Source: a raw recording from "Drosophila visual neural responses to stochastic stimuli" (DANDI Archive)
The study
The authors altered ion channel expression in single cell types of the fly motion-detection circuit and imaged neurons by two-photon microscopy while flies viewed visual stimuli, to ask how input timing relates to speed tuning. T4 (light edges) and T5 (dark edges) are direction-selective cells; T4 receives excitation from Mi1 and Tm3 and inhibition from Mi4 and CT1.

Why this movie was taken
It is one of many recordings and was not chosen for what it shows. By its label (T4T5_GC6f_Mi4) it is a genetic control: Mi4 driver, no manipulation. A living female's optic lobe is imaged (930 nm excitation); T4 and T5 carry GCaMP6f, brighter when calcium rises. Left: fluorescence, fixed contrast. Right: dF/F against each pixel's 25th percentile in this clip, from -95% (black) to +524% (white), dim pixels damped. The clip covers 0 to 59.69 s, the start of a longer recording: 195 frames, about 0.31 s apart, each averaging 4 raw frames (13 Hz assumed; the series header says 3 Hz). Stimulus content and timing and the scale are not stored. Frames appear already motion-corrected; 131 raw frames were moved back, so black margins and jumps can be artefacts. Stripes or uniform flicker are probably stray stimulus light. Bleaching was not corrected; orientation may be rotated or mirrored.

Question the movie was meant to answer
In this control fly, does calcium in T4 and T5 change during the session, and if so where and when?

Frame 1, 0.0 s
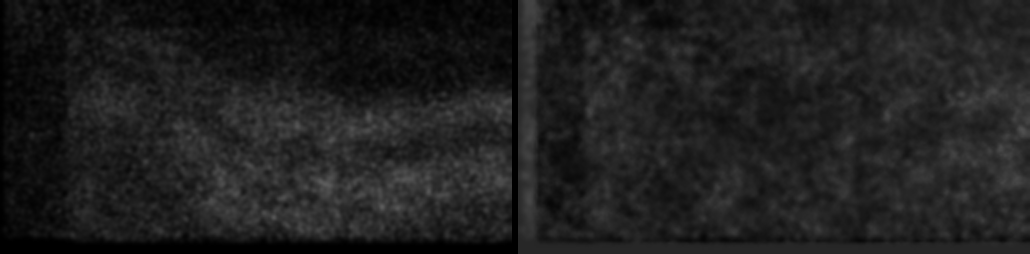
T4 and T5 cells, the first strongly direction-selective neurons in the fly's motion pathway, fill this field with GCaMP6f and are near their resting calcium level. From other work, T4 dendrites in the medulla's innermost layer compare signals from neighbouring points in space: Mi1 and Tm3 drive them, while Mi4 and CT1 inhibit them from the flank, so one direction of light-edge motion depolarizes them most. T5 does the equivalent for dark edges in the lobula. Both send axons to the lobula plate, where four layers each serve one direction of motion. The two dim, roughly parallel bands with a darker gap between them are probably layered T4/T5 neurites, perhaps lobula plate terminals, though dendritic layers cannot be excluded.

Mi4 carries a driver but no channel manipulation here, so its inhibition should be intact; the clip tests what normal T4/T5 calcium does over a minute.

At this moment, dF/F is low and mottled across the bands, with no compact active terminals. It is slightly higher at the end of the bands where they are most distinct, which could be weak activity or unbleached initial fluorescence. The grain in the close-up is mostly photon noise, so single specks should not be read as responding cells.

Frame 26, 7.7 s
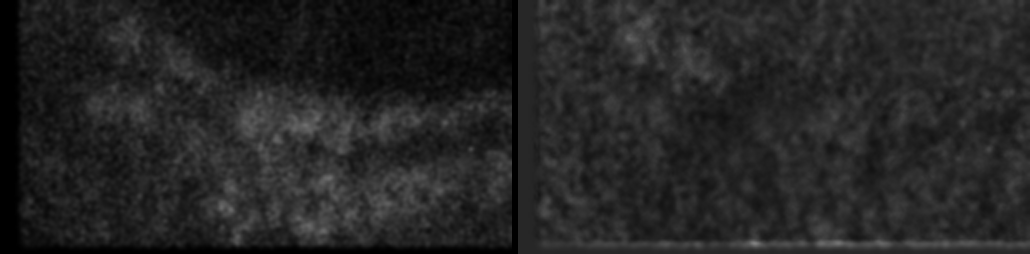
A local group of T4/T5 neurites is already active as the recording opens, returns to baseline and then rises again weakly. Two neighbouring clumps, in the strand curving away from the distinct bands, are bright by 0.6 s, peak near 0.9 s and decline gradually. They are still raised at 3.7 s, near baseline from about 4.3 s and slightly up again at 7.7 s. GCaMP6f-type indicators lose signal with time constants of roughly 0.2 to 1 s (PMC5138832), so a decline over some 3 s suggests sustained or repeated calcium entry.

These are probably terminals sharing a preferred direction or a patch of visual space, driven while Mi4 and CT1 inhibition leaves most others quiet. The faint light over unlabelled tissue is almost steady, so no large stimulus brightening accompanies the rise. Activity that is high within the first second may answer the start of scanning or stimulation, since two of three other control flies also brighten then; spontaneous activity remains possible. The main bands keep their shape and show little dF/F change, which argues against a large focus shift, though slight axial movement could contribute.

Correction: the faint elevation at the far end of the bands at 0.0 s is gone by 1.2 s, as the bands sharpen into clumps, so it was probably displacement rather than activity or bleaching.

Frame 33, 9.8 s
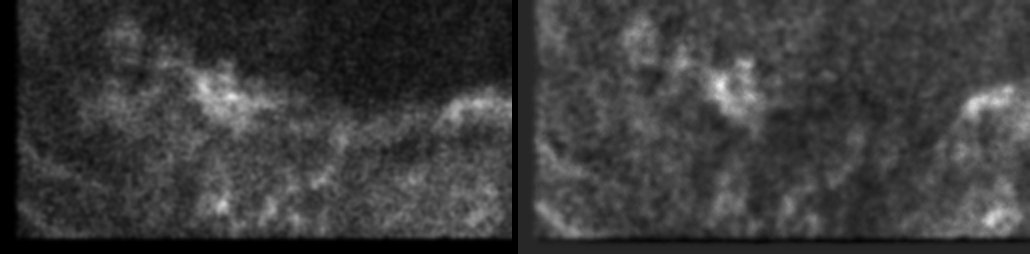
Several separate T4/T5 neurite groups become brighter just as light over the unlabelled tissue begins to rise, so they are probably answering a brightening visual stimulus. Through 8.0 s calcium stays near baseline. The background light climbs from about 8.6 s, nearly doubles by 9.8 s, and lifts dF/F everywhere. Beyond that shared rise, a clump where the curved strand meets the bands more than doubles its own signal, and an arch at the far end of the upper band more than triples; both are strongest at 9.8 s. Smaller spots light up in the lower band, and the two earlier strand clumps return.

The ramp over about a second, in compact patches, suits calcium entry into groups of terminals. T4 cells answer brightness increments and T5 cells decrements (PMC5582866), so T4 terminals are the likelier source, although both carry the sensor here. The upper band between the clump and arch keeps its signal, which argues against a wholesale change of section.

However, fine curved neurites appear that were not distinct before, and the frame offset jumps between 8.3 and 9.5 s, so a partly new optical plane may add to the change. The offset alone does not show that the brain moved, because stimulus light could mislead the alignment. Behavioural arousal cannot be tested here.

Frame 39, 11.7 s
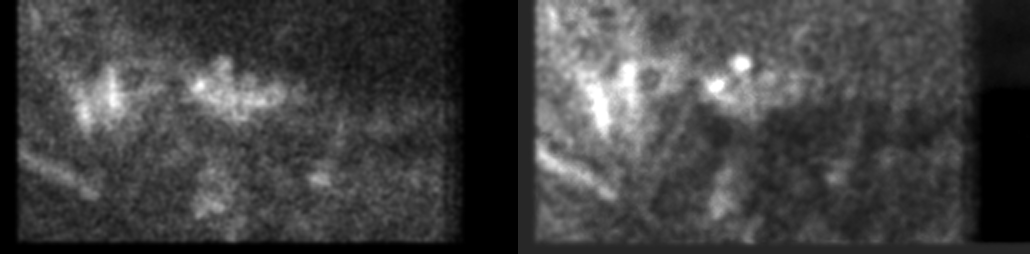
A calcium wave probably enters the T4/T5 neurites from the curved strand's side while the earliest active groups decay. From 10.8 s a bright patch appears at the field edge beyond the strand and spreads inward. By 11.7 s two elongated, nearly parallel processes beside the strand are intense, clearly nearer the band junction than the first patch. Such a step is what a moving edge would produce as it reaches the next retinotopic columns. The light over the unlabelled tissue is still climbing, so a widening bright area, as behind a light edge, is plausible and would favour T4.

The arch at the far end of the upper band loses most of its signal between 10.2 and 10.8 s, a plausible GCaMP6f decay. The band behind it then seems to dissolve, but mainly because added background light lowers its contrast: its own signal falls by only about a fifth.

The junction clump stays at more than twice its resting level throughout and develops two intense spots, so it is a good candidate for sustained calcium elevation. The thin straight neurite that stands out at 11.7 s, and the growing frame offset, leave room for some change of plane. The raised dF/F in unlabelled tissue is stray light, so dF/F alone overstates activity here.

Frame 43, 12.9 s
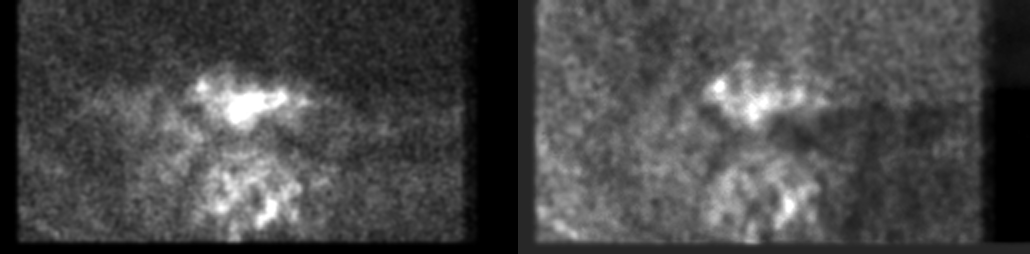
The calcium wave moves on through the T4/T5 neurites, from beside the curved strand to the band junction and the lower band beneath it. The two elongated processes become a broader active mesh by 12.0 s. Activity peaks at about 12.0 s beside the strand, near 12.3 s midway, and at 12.9 s under the junction clump, by which time the first site is close to rest. Because T4/T5 terminals are retinotopic, an edge driving neighbouring columns in turn would do this.

The junction clump stays put and brightens by about half between 12.6 and 12.9 s, as lower-band spots light up beneath it. Calcium entry can be this fast. The thin straight neurite shifts and nearly leaves the field, so some tissue movement is possible and may reshape the mesh, but it could not carry the front while the clump holds its place.

The bands ahead of the wave look dark beside the background, yet their dF/F is not below baseline. Added stimulus light raises the dim surroundings proportionally more, and with it discounted those bands are near their resting level.

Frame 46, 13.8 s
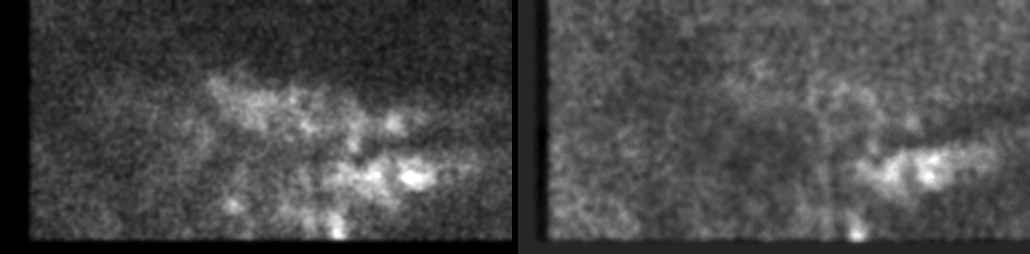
Calcium activity continues to sweep through successive groups of T4/T5 neurites, now from the band junction toward the far end. In the lower band, spots flare beneath the junction and a new one appears farther along by 13.2 s. That one extends onward by 13.5 s, and by 13.8 s the active stretch lies well beyond it while the earlier sites have dimmed. In the upper band, activity also spreads along its length but weakens as it goes. The junction clump loses about half its signal between 13.2 and 13.8 s, a plausible GCaMP6f decay.

The upper band's near tip and several lower spots move only slightly between frames, far less than the active front, so lateral tissue drift cannot explain the sweep. A moving edge crossing retinotopic columns probably does. The light over unlabelled tissue stops rising at about 13.2 s, as if the stimulus had just finished brightening, which suits a light edge and hence T4. Some axial motion may remain.

The lower band carries the stronger response along most of its length. If the bands are lobula plate layers, the lower one would hold terminals preferring this direction.

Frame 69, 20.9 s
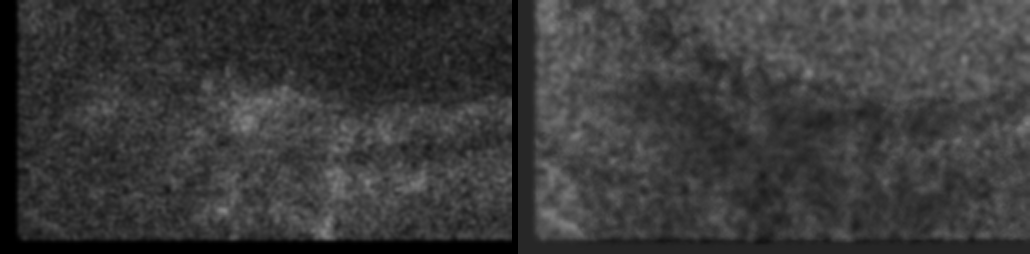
The T4/T5 population returns to rest after the sweep, which runs off the far end of the bands. The intense lower-band groups lose most of their signal between 13.8 and 15.1 s, when the remaining raised activity lies farther along both bands. The near tip, band clumps and vertical neurites below them stay recognisable, so the loss is mainly calcium clearance with GCaMP6f decay. It is too fast and too local for bleaching.

The light over unlabelled tissue stays high and steady throughout this interval, so the stimulus is probably bright but no longer changing. It keeps dF/F well above zero everywhere; with it discounted, both bands are back at their earlier resting level by 17 to 20 s. Quiet terminals are what intact inhibition and an absence of motion would give.

A small group of upper-band clumps toward the far end flares separately at 16.6 to 16.9 s and fades by about 17.5 s, with a weaker return near 20.0 s. These occur in place without an ordered front, so they are probably spontaneous or local responses, though a slight change in depth could contribute. The upper band's near tip also brightens modestly from about 18.5 s and stays raised to about 20 s.

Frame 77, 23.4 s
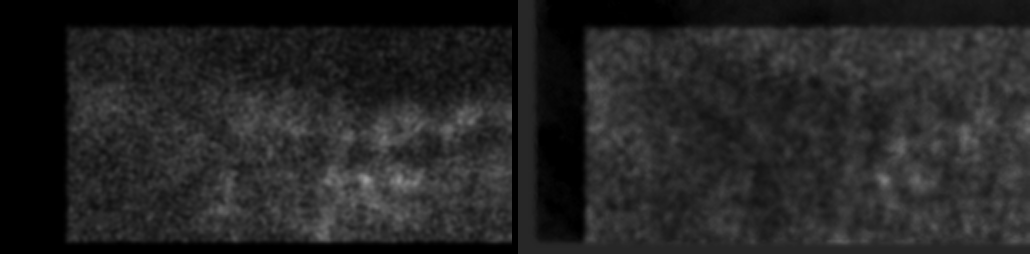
The bright phase of the stimulus probably ends here, and a few T4/T5 neurite groups partway along the lower band begin a modest calcium rise. The light over unlabelled tissue starts to fall at about 21.5 s and has lost some 40% by 23.4 s. That is why dF/F sinks across the field, and it need not mean falling calcium. A spreading dark area, as behind a dark edge, would explain it and would favour T5, which answers brightness decrements (PMC5582866).

Upper-band clumps become more distinct by 22.5 s, largely because their background dims. Then two compact lower-band spots brighten between 23.1 and 23.4 s while the vertical neurite nearby stays in place. Local brightening against falling light suits calcium entry into a few terminals, though slight refocusing could contribute.

The frame offset jumps between 21.2 and 21.5 s, but the bands and clumps keep their outlines and nearly their places across it. The jump is therefore weak evidence for brain movement and may be an alignment change prompted by the changing light. The near tip's dimming across the jump could be slow calcium clearance or a small change of plane.

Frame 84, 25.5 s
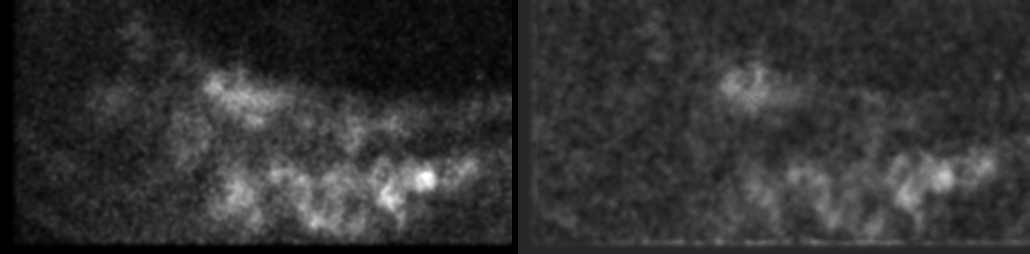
T4/T5 calcium rises in local groups and then moves along the lower band, in the same direction as the earlier sweep. The lower-band spots seen at 23.4 s brighten and extend toward the far end by 24.0 s, as a separate patch lights up by the curved strand. That patch spreads toward the junction by 24.3 s. By 24.6 s it has faded and the first lower-band group is weaker, while the upper band's near tip and the lower neurites beneath it rise. The lower clump peaks at 25.2 s, then drops as clumps farther along the band flare at 25.5 s, although the near tip stays raised.

The return of the frame offset at 23.7 s could have refocused the first group, but the later hand-over occurs with little offset and recognisable bands, so it is very probably calcium. Strand first, then junction side, then farther along the band repeats the order from 10.8 to 13.8 s.

This time the light over unlabelled tissue is falling, and is nearly back to its low level by 25.5 s. The two sweeps would therefore suit a light edge and then a dark edge moving the same way, seen by T4 and then T5. Again the lower band answers more strongly, as expected if both cell types with this preferred direction end in the same layer.

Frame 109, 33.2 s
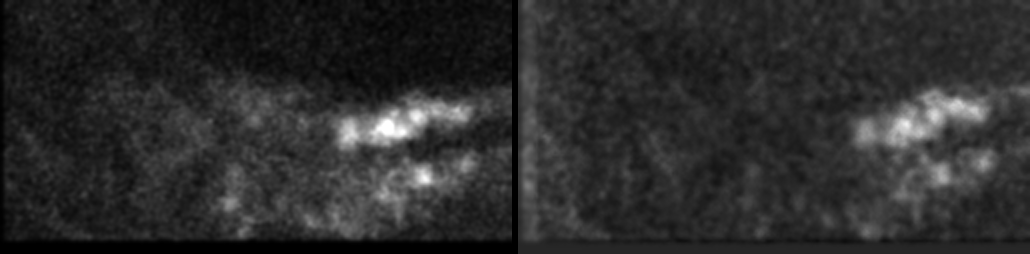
T4/T5 calcium finishes its sweep, clears, rests for a few seconds, then rises strongly at the far end of both bands. The far part of the lower band is most intense at 25.8 s and near baseline by 26.8 s. The upper band's near tip and junction fade much more slowly, with a small rebound near 27.5 s, and approach rest only at about 31 s. That is too slow for GCaMP6f decay alone, so calcium entry probably continued there. Thin vertical neurites come into view around 28.6 to 30.8 s, however, so the tissue may also have drifted slightly in depth. At 32.0 s both bands are close to rest.

Activity starts at the field edge by 32.6 s, and by 33.2 s a chain of upper-band clumps is flaring, with weaker lower-band spots beneath it. The gap between the bands stays in place and the junction side stays quiet, which favours calcium over refocusing. One lower-band spot lies about where one flared at 25.5 s, so the same terminals may be responding again.

The light over unlabelled tissue, low and steady since about 27 s, begins to climb at about the same time. A new light edge is therefore likely, but the upper band now dominates and no junction-side rise was seen first. An edge moving in a different direction, favouring another lobula plate layer, would explain this.

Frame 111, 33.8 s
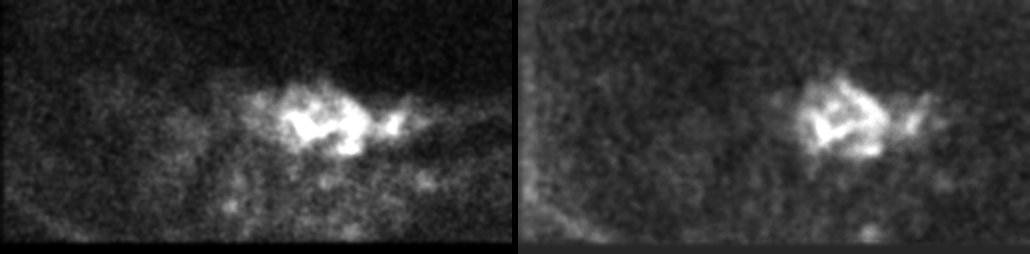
A calcium wave now runs through the T4/T5 neurites of the upper band from the far end toward the band junction, opposite to the earlier sweeps. The far-end clumps bright at 33.2 s dim as neighbours nearer the junction flare at 33.5 s. By 33.8 s the strongest signal is a branched cluster nearer still, probably terminals and their connecting neurites. The trailing end loses most of its signal within about 0.6 s, which fits GCaMP6f decay.

The lower band's spots stay in place while fading, so lateral tissue movement cannot carry the front, although a small depth change could alter the cluster's outline.

An edge crossing the retinotopic columns in reverse would explain this. The upper band's dominance, compared with the stronger lower-band flares during the opposite sweeps, supports the two bands being layers with opposite preferred directions. The stimulus record would be needed to confirm it. The rise at 33.2 s was therefore probably the start of this wave.

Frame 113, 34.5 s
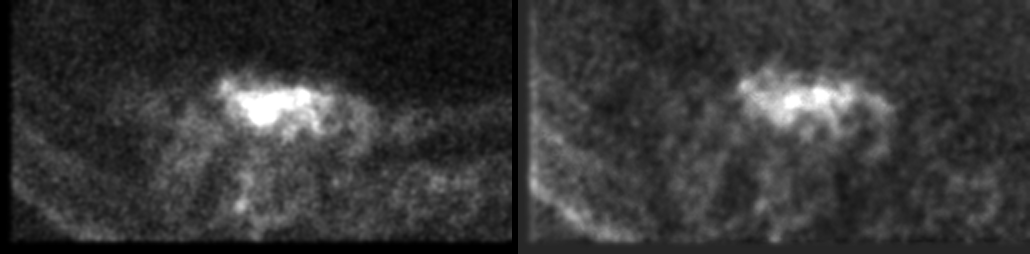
The calcium wave in the upper-band T4/T5 neurites continues toward the band junction and, by 34.5 s, reaches the band's near tip. The outlying far-side clump, bright at 33.8 s, fades by 34.2 s as activity spreads into neighbours on the junction side. By 34.5 s the branched cluster's far side is only a faint arc, while the strongest signal lies nearer the tip. This supports successive terminals filling with calcium and clearing it, as a reverse-moving edge would produce across retinotopic columns.

The front overlaps from frame to frame, so many columns are active together, and slow GCaMP6f decay probably broadens it. The lower-band spot beneath the junction drifts slightly the opposite way, so lateral movement cannot carry the wave.

However, the correction offset grows, and the lower neurites and the curved streak in the corner become more distinct together. These modest rises are probably a depth shift rather than new activity, and the same shift may alter the cluster's shape.

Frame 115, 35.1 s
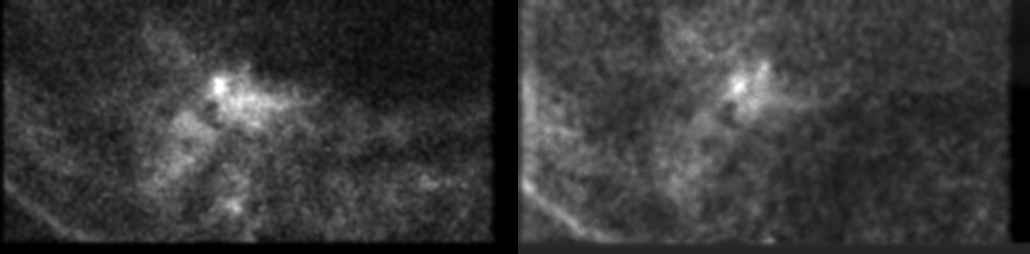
The reverse calcium wave in the T4/T5 neurites narrows onto the upper band's near tip as the terminals behind it clear, and the curved strand beyond the tip begins to brighten. The far side of the branched cluster, still strong at 34.5 s, is faint by 34.8 s. By 35.1 s the strongest signal is a compact spot at the tip, with a weak tail along the band. The tip and the lower neurites beneath it shift only slightly and together, so lateral movement cannot account for this much larger retreat. An edge leaving successive columns would, with GCaMP6f decay setting the trailing fade.

The strand roughly triples its own signal between 34.8 and 35.1 s. Since it led the earlier sweeps, answering last is what reversed motion across the same columns should produce, so it is probably the wave's next step.

Some movement is also likely. Structures blur and the corner streak is doubled at 34.8 s, and a faint oblique process appears beyond the tip at 35.1 s. A slightly different depth may therefore add to the strand's rise and to part of the cluster's fading.

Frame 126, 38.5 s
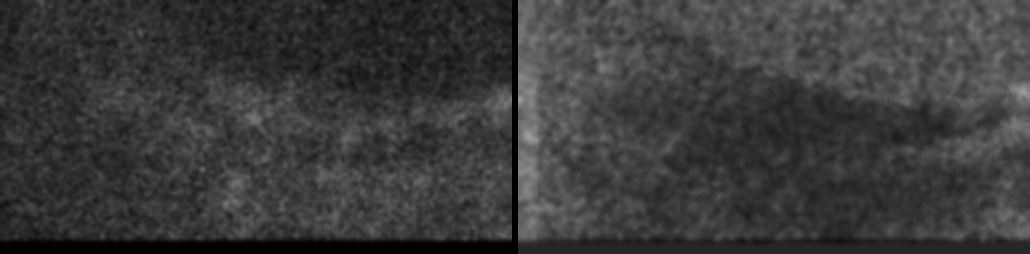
The reverse calcium wave passes into the curved strand and ends, and the T4/T5 neurites return to rest. The strand is brightest at 35.4 s, after the tip, and has lost most of its signal by 36.0 s, a pace that fits GCaMP6f decay. An offset change over the same frames may contribute. The tip's two compact spots stay in place while weakening from 35.1 to 36.3 s and are almost gone by 36.9 s. Fading over more than a second is plausible after strong activity, perhaps with some calcium entry continuing.

Away from the wave, one lower-band group toward the far end flares at about 36.6 s and fades within a second, so a few terminals may still respond locally.

From about 37.2 s the bands look blurred. The light over unlabelled tissue is climbing to a plateau reached near 38.2 s, and this added light lowers their contrast while leaving dF/F above zero. With it discounted, the bands lie about a fifth below their level before the wave. A small change of plane could do this, as could slightly lower resting calcium.

By 37.8 to 38.5 s, weak streaks at the bands' far end flank a dark strip, so a slightly shifted band explains them better than a new response.

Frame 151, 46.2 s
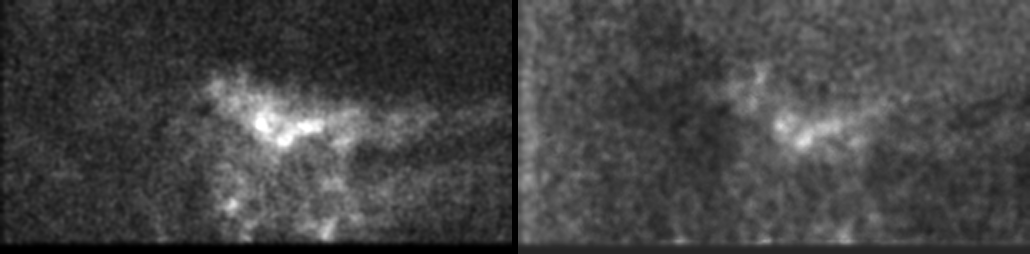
The T4/T5 neurites stay mostly quiet for about six seconds, then a second reverse calcium wave runs from the far end of the bands to the junction. Upper-band clumps at the far end light up first at 45.2 s. By 45.5 s the active stretch is brighter and nearer, with weaker lower-band spots beneath it. By 45.8 s it has spread to the middle of the band, and at 46.2 s the junction's linked clumps are most intense while the far bands have dimmed. The lower-neurite spot stays almost fixed, so sideways movement cannot carry the front.

This repeats the order and upper-band dominance of the wave at 33 to 35 s. The light over unlabelled tissue stays high until about 45.8 s and then starts to fall. A dark edge moving the same way as the previous light edge would fit, and would favour T5 where T4 was likelier before. Its onset slightly precedes the clear fall in light, so the exact edge timing remains uncertain.

Until then the bands look diffuse because the steady stimulus light masks them; their dF/F is above zero, not below it. One brief exception comes at 41.5 to 41.8 s, when groups in the upper and then the lower band rise for about a second without a wave, perhaps spontaneously.

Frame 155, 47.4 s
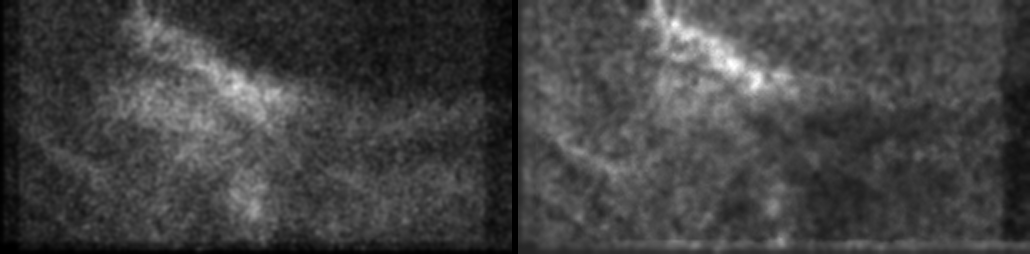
The second reverse calcium wave continues through the T4/T5 neurites, from the band junction to the near tip and on into the curved strand. The junction group is still intense at 46.5 s, as a looped cluster. Activity lies nearer the tip at 46.8 s, spreads as a broader patch past the tip by 47.1 s, and reaches the strand at 47.4 s. The terminals left behind clear within about a second, as GCaMP6f decay allows. The strand also came last in the reverse wave at 33 to 35 s, so the same columns appear to be crossed in the same order.

The light over unlabelled tissue is now falling, which supports a dark edge and hence T5.

Movement probably affects the details. A thin straight process appears beside the lower neurites at 46.8 s, looks doubled at 47.1 s and is gone by 47.4 s, and the lower-neurite spot blurs. The strand's oblique band also appears along its whole length at once, so a change of depth may add to it. Its fluorescence is weaker than the junction group's, yet its dF/F is higher, because dim neurites with a low baseline exaggerate dF/F. The strand's size of response is therefore less certain than its place in the sequence.

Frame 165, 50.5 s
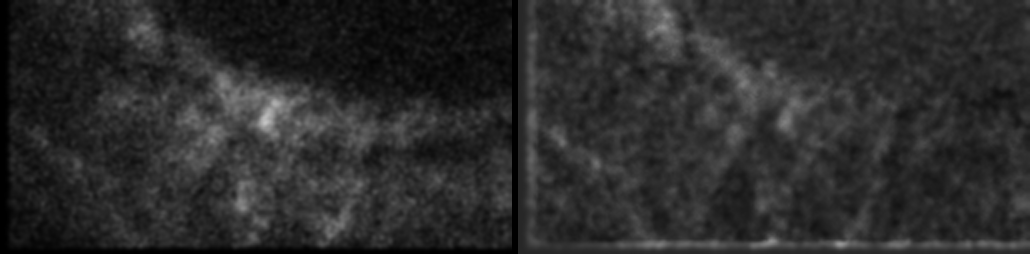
The T4/T5 wave has passed, but calcium probably stays raised in its wake and two local groups respond again. The oblique band in the curved strand dims by 48.0 s, yet the strand stays at roughly twice its resting level until about 50.2 s. The junction clumps likewise hold a raised level until then. GCaMP6f decay alone would not last so long, so calcium entry may continue, or the tissue may lie at a slightly different depth.

A spot just above the lower neurites brightens from 48.6 s, peaks at about 49.2 s at well over one and a half times its starting level, and has largely faded by 49.8 s. The lower band also flares at its far end at 49.2 to 49.5 s and is gone by 50.5 s. Both appear while the offset is small, so calcium entry followed by GCaMP6f decay is plausible. The light over unlabelled tissue falls from about 47.7 to 50.5 s, so these groups may be answering the darkening stimulus rather than firing at random.

Thin processes beneath the junction appear at 49.5 s and change course by 49.8 s, however, so the depth is probably still shifting slightly. The bands' far parts have little response beyond the brief flare. The compact spot at the upper band's near tip at 50.5 s is only weakly raised, so it is not clearly a new response.

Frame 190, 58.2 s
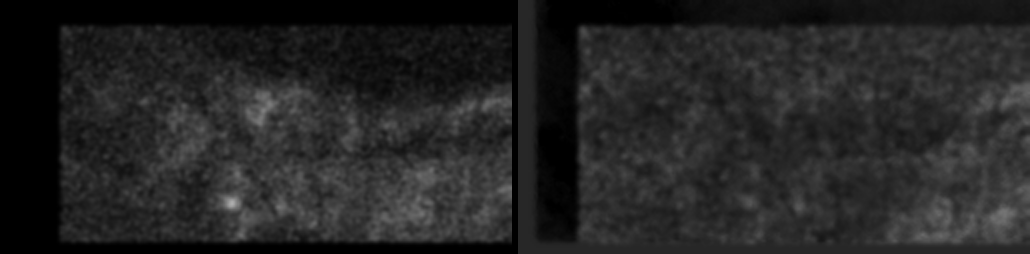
The T4/T5 neurites settle to rest for several seconds, then signal rises at the far end of both bands as the light over unlabelled tissue begins to climb again. The curved strand, still raised at 50.5 s, fades by 52.9 s, and the junction by about 53 s. From then until 56.9 s the neuropil stays close to baseline dF/F with its two bands recognisable, so no calcium wave is seen. The light is low and steady over the same seconds, so the quiet is what intact inhibition would allow when no effective motion is present, although weak responses could be hidden. The strand's faint return at 55.7 s is too brief and small to count as a response.

By 58.2 s the lower band's far end and, less strongly, the upper band's are raised, while the lower-neurite spot stays in place and the gap between bands persists. Background light has been rising since about 57.2 s. It adds to dF/F everywhere, but the upper far end exceeds that shared rise, so some calcium entry is likely, perhaps in T4 if a light edge is starting.

The frame offset jumps at 57.2 s, but the anatomy keeps its form and moves little, so the jump may be an alignment change rather than brain movement. No advancing front is visible yet.

